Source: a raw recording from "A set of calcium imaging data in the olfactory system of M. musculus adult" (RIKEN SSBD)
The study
Two-photon GCaMP imaging in the olfactory system of living adult mice, comparing activity during nasal airflow and during odors at several dilutions.

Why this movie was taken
It is one recording of a valeraldehyde and benzaldehyde concentration series, collected to compare activity across odors and dilutions. The mouse is tracheotomized, with artificial sniffing, one cycle per 0.6 s (inferred). Mitral/tufted cells of the olfactory bulb express GCaMP3 (brighter when calcium rises); that these are dendrites in glomeruli is inferred. The odor, benzaldehyde 1:2700, is read from the file label 'Bz2700'. Stimulus times are not recorded; onset at about 55 s is inferred from other trials of the series, and the offset is unknown. Both panels show the same 509 x 24 µm strip (0.66 µm per pixel, enlarged 3x). Top: fluorescence, fixed contrast. Bottom: dF/F against the mean of 48-53 s, blurred by 4 µm: black no change, red +30%, yellow +80%, white +150% or more, blue -25%, cyan -50%. 207 frames, 0.106 s apart, each the mean of 3 scans, cover 48.0 to 69.8 s of a 73 s recording. No motion or bleaching correction; detector offset not subtracted.

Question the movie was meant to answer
Does fluorescence along the strip change around the inferred odor time, and if so where, when and in which direction?

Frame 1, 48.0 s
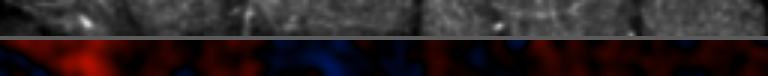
Mitral and tufted cells, the output neurons of the olfactory bulb, carry the GCaMP3 here, and the strip probably crosses their dendritic tufts in several glomeruli. Each glomerulus gathers axons from sensory neurons sharing one odorant receptor. Their glutamate depolarizes the tufts, calcium enters through NMDA receptors and voltage-gated channels, and GCaMP3 brightens, while periglomerular and granule cells supply inhibition. Because the mouse breathes through a tracheotomy, artificial sniffing sets nasal airflow independently of breathing. Airflow alone can drive some sensory neurons, which in other work respond to mechanical stimulation as well as odor [PMC13116878]. The experiment asks which tufts benzaldehyde at 1:2700 excites or suppresses beyond that background.

About 7 s before the inferred onset, the tissue shows finely textured domains separated by narrow dark gaps, probably glomerular borders or blood vessels; small bright spots may be cell bodies or thick dendrites. Activity is not uniform: tufts near one end of the strip, around a bright spot, sit roughly 15-20% above their 48-53 s mean, while a mid-strip patch lies less than 10% below its own. This is probably spontaneous or airflow-driven activity, though slight tissue motion or noise could contribute, especially where baseline is dim. Elsewhere, calcium stays close to baseline.

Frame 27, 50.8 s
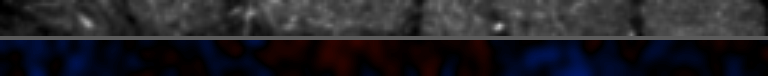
The tufts are still in their pre-odor state, and the signal at the bright-spot end already follows the artificial sniff. After its early elevation is lost within about 0.3 s, it rises and falls about every 0.6 s, high near 48.6, 49.2, 49.8 and 50.4 s and low between, by roughly 5-10% either way. The domain beyond the cell-like spot pulses almost in step but more weakly, by about 3-7%. The mid-strip patch that began low is now at or just above its mean, so its initial dip was not lasting suppression.

Airflow pulses probably cause this, briefly depolarizing some tufts on each sniff; in other work, airflow alone activates sensory axons in about half of glomeruli [PMC13116878]. Because breathing is diverted through the trachea, a rhythm at the sniff period points to nasal airflow rather than respiration. Airflow could also move the tissue: the bright spot shifts by a fraction of a micrometre in the same rhythm as it dims and brightens, so movement may contribute at that end. Any benzaldehyde effect must outlast or exceed this background.

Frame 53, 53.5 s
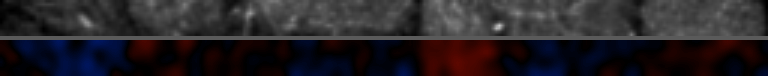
The tufts are still in the pre-odor state, and the airflow rhythm continues, with glomeruli taking different phases of it. The bright-spot end and the domain beyond the mid-strip cell-like spot rise together near 51.6, 52.1 and 52.8 s and fall together between, reaching about 8-10% and 5% below baseline. The long domain before the central gap changes by only 1-2%, mostly in the opposite sense. Different phases are what airflow would produce if sensory axons of different receptors fire at different delays, although a tilted tissue movement could also give opposite signs.

The tuft just beyond the central gap behaves less regularly. It dips about 7% near 53.2 s, then climbs to roughly 8-10% above its mean by 53.5 s, and the rise stops sharply at the gap. A change confined to one whole domain suggests shared receptor input more than noise. It precedes the inferred onset and is small, so it is probably not benzaldehyde-driven.

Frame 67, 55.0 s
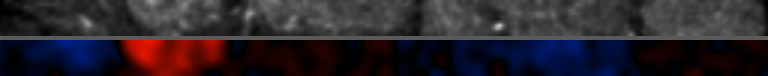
One glomerulus has probably begun to respond to benzaldehyde. The tufts of the domain next to the bright-spot end stay near baseline through 54.9 s, then gain about 20%, and up to 30% in places, by 55.0 s, more than this domain showed on any earlier sniff, and brighten in raw fluorescence. The rise fills a domain about 70 µm wide and stops at its borders, as expected if sensory axons sharing one receptor fire together and depolarize these dendrites. It matches the inferred onset, but only one time point shows it; persistence would separate odor from a sniff or movement.

The other domains stay within or close to their sniff-locked range. The domain beyond the cell-like spot is about 7% low, but that is a trough of its usual rhythm, so odor-driven inhibition is not evident. The bright-spot end makes its deepest pre-odor dip, about 15% at 53.7 s, and recovers to slightly above baseline by 54.0 s, faster than GCaMP3 usually decays. Tissue movement therefore probably contributes to the fluctuations there.

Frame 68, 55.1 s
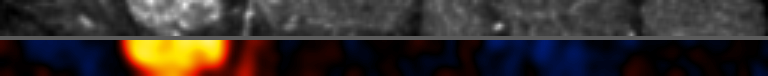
The glomerulus beside the bright-spot end is now strongly excited: in about 0.1 s its tufts go from roughly 20% to around 80% above baseline, and they brighten plainly in raw fluorescence. A second, larger step in the same domain supports a benzaldehyde response over a one-off fluctuation. Sensory axons sharing one receptor are probably firing together, and their glutamate, perhaps boosted by dendrite-to-dendrite excitation within the tuft, drives calcium in faster than it can be cleared. Most of the domain rises at once, less toward one lower edge.

Just outside it, a strip around a thin bright process gains about 15%. This could be a tufted-cell dendrite receiving the same input, but the process also looks sharper than before, so movement or out-of-focus light may contribute. The other domains stay near baseline, with the weak mid-strip dip unchanged. Excitation is therefore selective so far, with no clear spread of inhibition.

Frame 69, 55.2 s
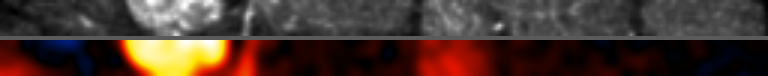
A second group of tufts, just beyond the central gap, now joins the excitation: in about 0.1 s its calcium goes from baseline to about 20% above it, with slight brightening in raw fluorescence. The rise spans about 50 µm and again stops at the gap, suggesting a single glomerulus with its own receptor input. It trails the first by about 0.2 s and is much weaker, as expected if its receptor binds benzaldehyde less well. It is already about twice the rise this domain made at 53.5 s, so airflow alone is a doubtful cause, but only one time point shows it.

The first glomerulus climbs further, to about 115% on average, its third consecutive increase. That makes an odor response there more convincing, with calcium entry still outpacing clearance. The mid-strip dip beyond the cell-like spot has disappeared, arguing against sustained inhibition. The edge of the bright-spot end also rises, by nearly 20%, from a signal that was steady before the odor, so this may be a third responding group of tufts.

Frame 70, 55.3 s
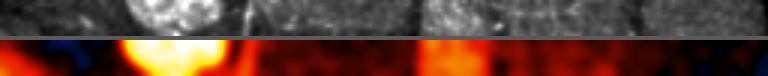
The second glomerulus, just beyond the central gap, now far exceeds its airflow-like swings: in about 0.1 s its tufts go from about 20% to about 50% above baseline and brighten clearly in raw fluorescence. That is at least five times their rise at 53.5 s, so airflow alone is unlikely; benzaldehyde is probably recruiting a second receptor's sensory axons, later or more weakly. The increase fills the domain between the gap and the cell-like spot and falls off steeply at both borders, as expected for tufts sharing one input.

The first glomerulus still climbs, to about 130% and more in its core, but its active area barely widens, so the excitation is not spreading sideways. The tufts at the strip's edge also rise again, to about 35%, which strengthens the case for a third responding group. The tufts on either side of the second glomerulus gain about 10-15%, which could be weak input, airflow or out-of-focus light. The far-end domain stays near baseline, and no suppression is evident.

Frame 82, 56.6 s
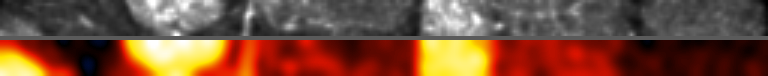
Three groups of tufts now hold high calcium, so the benzaldehyde response is sustained well beyond any airflow swing seen earlier. The first glomerulus stops climbing at about 55.7 s, near 145%, probably because calcium entry and clearance now balance, though indicator saturation or receptor adaptation could also cap it. It already pulses with the sniff: high at 55.7 and 56.3 s, and lower, near 125%, at 56.0 s.

The second glomerulus jumps from about 60% to 90% by 55.7 s, then levels off near 90-110%, so it is later rather than much weaker. Tufts at the edge of the bright-spot end rise in parallel to about 100% and brighten in raw fluorescence; this is probably a third glomerulus, cut off by the strip, rather than movement.

Weaker responses also appear. The long domain before the central gap, which changed by only 1-3% before the odor, reaches 15-19%, filling the whole domain, and the domain beyond the cell-like spot pulses between about 10% and 20%. Both probably receive weak benzaldehyde input. The far end gains only 5-10%. Small dips near the bright spot come and go with the sniff, so lasting inhibition remains unproven.

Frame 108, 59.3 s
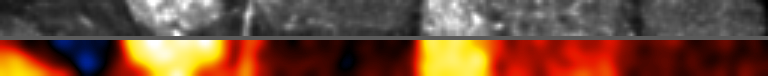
The three excited glomeruli stay active for another 2.7 s, so benzaldehyde drive probably continues, but they diverge. The first now pulses plainly at the 0.6 s sniff, and its peaks shrink from one sniff to the next, from about 143% at 56.9 s to 119% at 59.3 s, while its troughs fall faster, to about 85%. Its sensory axons probably fire a burst each sniff and gradually adapt or are inhibited presynaptically. The second pulses less deeply and keeps peaks near 100%; the third, at the strip's edge, slides from about 105% to 70%.

The domain beyond the cell-like spot builds up instead, its sniff peaks growing from about 20% to 34%, which makes a fourth, slow response likely. It peaks when the first glomerulus is in its trough, about 0.25 s later in each sniff. A different sniff phase explains this well; mutual inhibition could contribute. The long domain's weak response fades from about 15% to 5-10%.

Tissue around the bright spot swings between baseline and about 10-15% below it every sniff, as it did before the odor, with a mean only slightly lower. That does not establish suppression.

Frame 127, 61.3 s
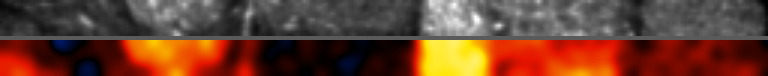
The excited glomeruli now differ in how steadily they hold calcium. The first swings between about 70% at its sniff troughs (59.6, 60.3 and 60.8 s) and 95-110% at its peaks, then falls past its usual trough to about 50-60% at 61.3 s. Its sensory axons probably fire in bursts, with clearance partly catching up between them. The thin bright process and, more weakly, the third glomerulus follow the same rhythm; the third ends near 35%. The steadily lower peaks probably reflect adaptation or presynaptic inhibition, and the last drop may mark a larger loss of drive.

The second glomerulus stays near 100-110%, with its sniff ripple now shallow, so benzaldehyde still drives it. Beyond it, the fourth keeps rising to about 35-40% on average, while one small spot in it reaches nearly 60%, strengthening the case for a slow response. The far-end domain has also crept up, with sniff peaks near 20%, and may be weakly recruited too.

Around the bright spot, the signal still alternates between baseline, as at 60.6 s, and about 10-15% below, as at 60.9 s, so steady suppression there is not supported.

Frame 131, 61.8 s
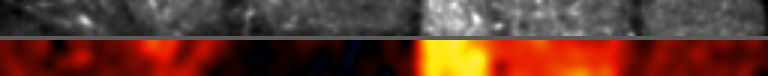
The first and third glomeruli are losing their calcium: the first falls steadily from about 50-60% to roughly 25% above baseline, and the third from about 35% to 10-15%. The thin process beside the first returns to near baseline. The decline spans most of a 0.6 s sniff cycle without the rebound seen earlier, so the low at 61.3 s was more than a sniff trough. Sensory drive here has probably weakened sharply, leaving calcium clearance and GCaMP3 decay to dominate. The odor has probably ended: in other trials of this field, with either odor, several glomeruli also start to fall steeply between about 61 and 62 s.

The second glomerulus holds about 85-100% and the fourth about 36%, so excitation does not end together. Their receptors may release benzaldehyde more slowly, or their inputs may still be firing. In other work, some glomeruli likewise show glutamate input that returns only slowly after the odor stops [PMC8059884].

Around the bright spot, the signal rises to about 12% above baseline by 61.8 s as the spot sharpens. This falls on its usual sniff peak, so release from inhibition need not be invoked.

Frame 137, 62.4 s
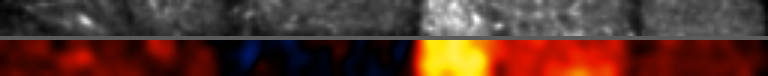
Benzaldehyde excitation is now fading in some glomeruli and persisting in others. The first glomerulus continues down from about 25% to 10-15% above baseline, more slowly than before and with no sniff-locked rebound. Its sensory input has therefore probably fallen close to background, leaving residual calcium and GCaMP3 to decay. The thin process beside it drops slightly below baseline, by about 5%. The second glomerulus still holds 85-100%, and the fourth stays near 30-40%, so these tufts are probably still receiving glutamate, perhaps because benzaldehyde lingers at their receptors. GCaMP3 decay alone should have lowered a signal this large by now.

Around the bright spot, the signal drops from about 12% above baseline to slightly below it by 62.1 s, then recovers to about 15% by 62.4 s while the spot itself dims and sharpens again. That is one sniff cycle, as seen there since before the odor. The fall is fast for GCaMP3, so small movement tied to airflow probably contributes. Weak dips before the central gap are patchy and do not establish suppression.

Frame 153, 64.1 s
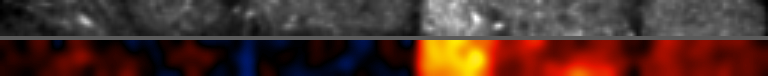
The second glomerulus is now starting to lose its persistent response. Its sniff peaks slip from about 95% at 62.7-63.3 s to 87% at 63.9 s, and by 64.1 s it is near 70%. The fourth pulses between about 29% and 35%, then falls to about 20% at 64.1 s. Their glutamate input is probably starting to drop, as odor leaves slowly or receptors adapt. The last sample falls toward a sniff trough in both, so the size of the decline needs confirming. The first glomerulus is within about 10% of baseline, with calcium mostly cleared.

The bright-spot end still gains and loses 10-15% about every 0.6 s, high near 62.4, 62.9 and 63.6 s. The far-end domain, nearly still before the odor, now pulses between about 11% and 22% and is high between those times. A fixed sniff-linked movement should have shown there before the odor, so this growing rhythm is more likely weak, late sensory drive at its own sniff phase.

The narrow strip around the thin process past the first glomerulus stays about 8-10% below baseline. The same strip rose with the odor, so lowered activity after excitation is possible, but a slight tissue shift would look similar.

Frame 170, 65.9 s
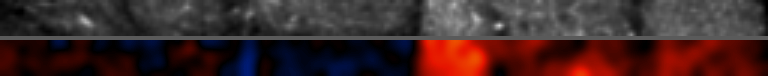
The second glomerulus is now clearly losing its benzaldehyde response. Its sniff peaks drop from about 80% at 64.5 s to 66% at 65.0 s and 50% at 65.7 s, and it reaches about 35% by 65.9 s, dimming in raw fluorescence. A decline spanning several sniffs settles the doubt at 64.1 s: this is not just a trough. Halving takes about 1.5 s, against about 0.5 s in the first glomerulus, and each sniff still brings a partial recovery, so sensory input here is probably tapering, perhaps as odor leaves its receptors slowly, rather than stopping abruptly and leaving only GCaMP3 decay.

The fourth glomerulus pulses in step with the second. Its peaks slip only from about 30% to 24% and its troughs from 18% to 13%, so it fades slowly. One small spot keeps about 45-50% at the peaks, possibly a dendrite with stronger input. The far-end domain pulses too, between about 12% and 23%, probably weak lingering drive.

The long domain before the central gap stays within about 3% of baseline on average, giving no evidence of inhibition. The bright-spot end keeps its own rhythm, still compatible with sniff-linked activity or movement.

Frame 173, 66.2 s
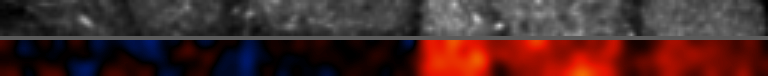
Calcium climbs again in the fourth glomerulus: over about 0.3 s its tufts go from roughly 12% to 24% above baseline across most of the domain between the cell-like spot and the far gap, and the small hot spot goes from about 28% to 40%. Sensory axons probably fired another burst, driven by a sniff carrying residual benzaldehyde or by airflow alone. This is the next beat of the 0.6 s rhythm, arriving after the peak near 65.7 s.

The second glomerulus pauses in its decline, dipping to about 28% and returning to about 36%, which fits renewed input briefly offsetting clearance. The peak is still lower than the previous one, so the overall loss continues. The long domain before the central gap stays at baseline, and its patchy dips give no support for lasting inhibition.

Tufts at the bright-spot end do the reverse, going from about 7% above baseline to slightly below it in the last 0.1 s. Different sniff phases could explain this, though so abrupt a fall is quick for GCaMP3, and small movement may contribute there.

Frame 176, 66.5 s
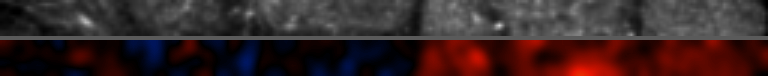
Calcium now drops steeply in the second glomerulus, so the pause at 66.2 s was brief. Its tufts fall at each step, from about 36% to 15% above baseline over most of the domain in roughly 0.3 s, and dim in raw fluorescence; a patch beside the cell-like spot stays somewhat higher. The earlier halving took about 1.5 s, so input was probably still propping up that slow decline and has now largely lapsed, leaving clearance to dominate. This is only half a sniff cycle, so it may be a trough between bursts. The fall is quick for GCaMP3, so a slight focus shift could add to it.

The fourth glomerulus falls as well, from about 24% to 13%, with its hot spot near 30%, and the far-end domain drops from about 16% to 10%. All three decline together, as expected between sniff bursts.

In the first glomerulus, calcium stays near baseline apart from a dip of about 10% at one edge. The border strip beyond also stays low; neither spans a whole glomerulus, so inhibition remains unproven.

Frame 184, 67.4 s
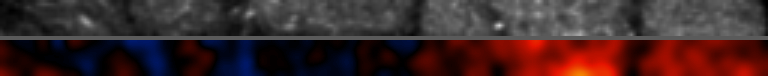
The fourth glomerulus is now pulsing with the sniff cycle as it slowly fades. Its tufts fall to about 8% above baseline at 66.6 s, rise to 20% by 66.8 s, sag to about 13% and climb again to about 23% at 67.4 s, when the hot spot reaches about 43% on average and over 50% at its centre. With the 66.2 s rise, that makes three highs 0.6 s apart, so sensory axons probably still fire a burst each sniff, from airflow or residual benzaldehyde. The hot spot may be a dendrite with stronger input.

The far-end domain pulses in step, while tissue around the bright spot does the opposite, dipping near 66.8-66.9 s. Before the odor, the fourth glomerulus rose together with the bright-spot end and the far end hardly pulsed at all. One fixed movement of the tissue could not produce that change of phase and size, so most of this rhythm is probably calcium, though the quick steps leave room for a small focus shift.

The second glomerulus barely rebounds, reaching about 15% at 66.8 s, and is near baseline by 67.3 s. Its steep fall was therefore mostly real loss of drive rather than a trough. The first stays near baseline, and its patchy low borders still do not show inhibition.

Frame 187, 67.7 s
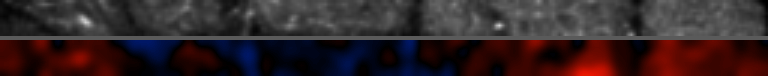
The fourth glomerulus enters another trough of its sniff-locked rhythm. Its tufts stay near 23% above baseline until 67.5 s, then drop to roughly 10% over much of the domain by 67.7 s, with a few patches at baseline. This is about half a sniff after the last peak, as expected if sensory axons fall silent between bursts and clearance takes over. The hot spot drops from about 43% to 24% but stays highest, consistent with a dendrite receiving stronger input.

The second glomerulus slips from a weak 7-10% to around baseline, so little drive remains there. The far-end domain declines in step, from nearly 20% to about 10%.

Tissue around the bright spot does the opposite, going from about 6% below baseline at 67.5 s to 8% above as the spot brightens and sharpens. Small sniff-linked movement may explain part of that, but this end keeps the rhythm it had before the odor, whereas the fourth's rhythm has shifted, so the two need not share a cause. The long domain before the central gap sits only 1-3% low, too weak to establish inhibition.

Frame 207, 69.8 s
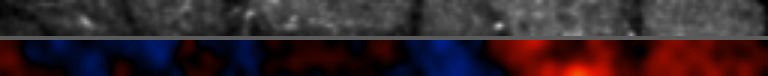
The second glomerulus, which lost its benzaldehyde response only seconds ago, has sunk below its pre-odor calcium level. It crosses baseline near 67.8-68.2 s, and from 68.3 s its tufts stay low, by about 7% on average and up to 11%, over most of the domain between the central gap and the cell-like spot. Unlike the earlier patchy dips, this one nearly fills a glomerulus and holds through both sniff phases, so rhythmic movement explains it poorly. A drop of about 10% also follows its response to valeraldehyde 1:2700 in another trial of this field, which favours real post-odor suppression. Adapted sensory axons may release less glutamate than before; in other work, suppressed calcium in these cells nearly always comes with reduced glutamate input [PMC8059884]. Local inhibition or slow focus drift remains possible.

The fourth glomerulus keeps pulsing, with peaks of about 19%, 18% and 13% near 68.1, 68.7 and 69.3 s, 15% at the end, and about 4-9% between; its hot spot peaks near 30-38%. Weak drive probably lingers but is fading. The far-end domain follows in step, and the bright-spot end swings oppositely.

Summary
Mitral and tufted cells receive glutamate in glomeruli from sensory axons that share one odorant receptor, so GCaMP3 brightening there reports which receptor channels are driven, and for how long. Before 55 s the tufts stayed near baseline, with small swings at the 0.6 s sniff that were probably airflow-driven or due to movement. At 55.0 s the first glomerulus brightened, exceeding 100% by 55.2 s and peaking near 145-150% at 55.7 s; its sniff peaks then shrank steadily to about 95% by 61.0 s. The second, just beyond the central gap, began about 0.2 s later and plateaued near 90-110%. Tufts at the strip's edge, probably a third glomerulus, reached about 100% by 56 s. The long domain before the central gap gave a weak, transient response, 15-19% at 55.4-56.6 s and about 5% by 60 s. A fourth, beyond the cell-like spot, rose slowly to about 35-40% by 61 s, and the far end crept up with it to sniff peaks near 20%. The first and third collapsed from about 61 s, when the odor probably ended, while the second held until about 63.5 s and reached baseline near 67.7 s. The fourth and the far end were still pulsing with the sniff at 69.8 s, when the second lay slightly below baseline.

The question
Yes: fluorescence rises strongly in specific glomeruli from 55.0 s, matching the inferred odor onset. The 55.2 s frame shows the first glomerulus strongly excited and the second starting. At 61.3 s the second dominates, the fourth is active and the first is weakening. At 66.2 s the second and fourth remain raised. The direction is overwhelmingly upward; the clearest decrease is the second glomerulus, about 7-10% low at the end, and dips around the bright spot are part of a rhythm present before the odor. The movie clearly answers where, when and in which direction calcium rises, but only partly whether any tufts are suppressed. One trial without recorded stimulus times or an airflow-only control cannot prove benzaldehyde caused the rise. Other trials of the same field help: responses there also begin near 55 s and several fall between 61 and 62 s, and at 1:100 benzaldehyde the long domain, weak here, exceeds 140%, as expected for a less sensitive receptor.

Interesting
1. The glomeruli keep different time courses: the first is fast and adapts, the long domain is weak and brief, the second outlasts the probable odor end by about 2.5 s before fading, and the fourth is slow and lingering. Receptor affinity, adaptation or presynaptic inhibition could set this; glutamate input with slow build-up or slow return is known from other work [PMC8059884]. I am confident of the difference, not the cause. Repeated trials across dilutions with recorded valve times, plus imaging of glutamate release, would separate these.

2. The second glomerulus falls about 7-10% below its pre-odor level from 68.3 s. This could be reduced glutamate from adapted axons or lasting inhibition. Confidence is moderate: it fills the domain, holds through both sniff phases, and recurs after valeraldehyde 1:2700, but focus drift remains possible. Longer recordings with a calcium-insensitive reference label, then local GABA-receptor blockade, would test it.

3. Glomeruli pulse at different phases of the 0.6 s sniff, and the odor changes those phases. The fourth rises with the bright-spot end before the odor, peaks about 0.25 s after the first glomerulus during it, and opposes the bright-spot end afterwards, while the bright-spot end keeps nearly the same phase. Fixed tissue movement cannot easily produce that, so much of the fourth's rhythm is probably neural; at the bright-spot end, movement remains a good explanation. Changing the sniff rate and pausing airflow would help, as would a z-stack to trace the fourth's hot spot, which may be a dendrite with stronger input.

